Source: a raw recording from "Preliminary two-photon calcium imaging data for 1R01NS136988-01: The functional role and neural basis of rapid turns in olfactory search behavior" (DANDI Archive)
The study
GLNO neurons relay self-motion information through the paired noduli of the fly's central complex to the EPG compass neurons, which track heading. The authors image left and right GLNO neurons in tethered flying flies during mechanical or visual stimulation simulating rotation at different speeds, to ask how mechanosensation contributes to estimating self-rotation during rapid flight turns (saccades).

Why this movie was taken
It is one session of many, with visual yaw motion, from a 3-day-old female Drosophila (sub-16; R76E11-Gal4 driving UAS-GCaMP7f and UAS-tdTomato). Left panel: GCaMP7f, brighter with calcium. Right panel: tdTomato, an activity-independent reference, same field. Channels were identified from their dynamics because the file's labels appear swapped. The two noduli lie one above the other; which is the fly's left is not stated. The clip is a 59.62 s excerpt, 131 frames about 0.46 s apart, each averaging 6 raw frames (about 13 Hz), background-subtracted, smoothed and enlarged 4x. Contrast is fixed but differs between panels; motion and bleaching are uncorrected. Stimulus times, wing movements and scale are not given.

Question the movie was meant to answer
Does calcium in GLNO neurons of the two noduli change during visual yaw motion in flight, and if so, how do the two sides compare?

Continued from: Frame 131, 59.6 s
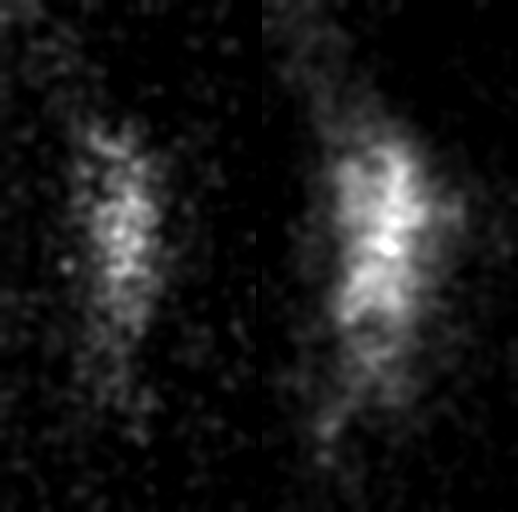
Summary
GLNO neurons carry self-motion signals into the paired noduli, where connectome work shows synapses onto PEN neurons that shift the compass bump. A difference between the sides could therefore signal turn direction. In this movie both sets of axons leave a low resting level in pulses and plateaus, mostly one side at a time. The lower nodulus leads at 0.9 to 1.4 s and the upper at 2.3 to 3.2 s, with a weaker upper plateau at 7.8 to 9.2 s. Both are raised together from 12.4 to 13.8 s. Upper-to-lower handovers follow at 17 to 19.3 s and 32.6 to 34.9 s, separated by lower responses at 22.5 to 24.3 s and 26.6 to 28.4 s. Reversals quicken from 39 s, with lower pulses near 39.9, 44.0, 47.2 and 49.5 s and upper activity between. A lower plateau at 51.8 to 53.2 s, a brief lower pulse at 55.0 s and a long upper response from 56.4 to 59.2 s end the clip. Response length, spacing and order vary, which fits changing input better than a fixed oscillation.

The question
The movie answers this partly. Calcium clearly changes in the GLNO axons of both noduli, usually in opposition: lower-dominant at 1.4, 19.3, 39.9, 49.5 and 51.8 to 53.2 s, upper-dominant at 2.3, 17.4, 41.3, 50.4 and 56.4 to 59.2 s. TdTomato changes much less, so focus alone cannot explain them. The sides are not strictly reciprocal (correlation about -0.3 after dividing by tdTomato), because both are raised near 12.4 s and both are weak at 25.7 s. Opposition is stronger in a later excerpt of the same session (about -0.7) and in another fly (about -0.8). Without stimulus times or wing movements, the movie cannot show that visual yaw causes the changes, which nodulus prefers which direction, or whether speed matters. Turn commands and spontaneous activity remain possible. Uneven labelling and focus prevent comparing absolute strength between sides.

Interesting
1. Both noduli are raised together for about a second and a half from 12.4 s. A shared input, such as arousal or flight state, could drive both sides, leaving little directional signal. The joint rise is fairly certain, but its cause is a guess, and fast opposite pulses could blur together. The later excerpt of the same session showed no such event. Unaveraged frames aligned to wingbeat and stimulus would test this.

2. The tract entering beside the upper nodulus brightens with upper activity, not lower. In another fly the tract at each end follows its nearer nodulus. This fits GLNO neurons innervating the nodulus of their own side [PMC6283239], so tract activity might report each side separately. Confidence is moderate, because the tract is dim here and focus shifts too. Single-cell labelling with volumetric imaging would test it.

3. Several upper-to-lower handovers, at 34.9, 43.6 and 47.2 s, make most of their upper fall and lower rise in one frame step. Oppositely tuned input or inhibition between the sides could each produce this, and averaging hides their order. Several lower responses also end without an upper one, so release from inhibition alone is unlikely to start a pulse. Silencing one side's GLNO neurons during controlled yaw reversals would show whether the other side's pulses outlast their normal end.

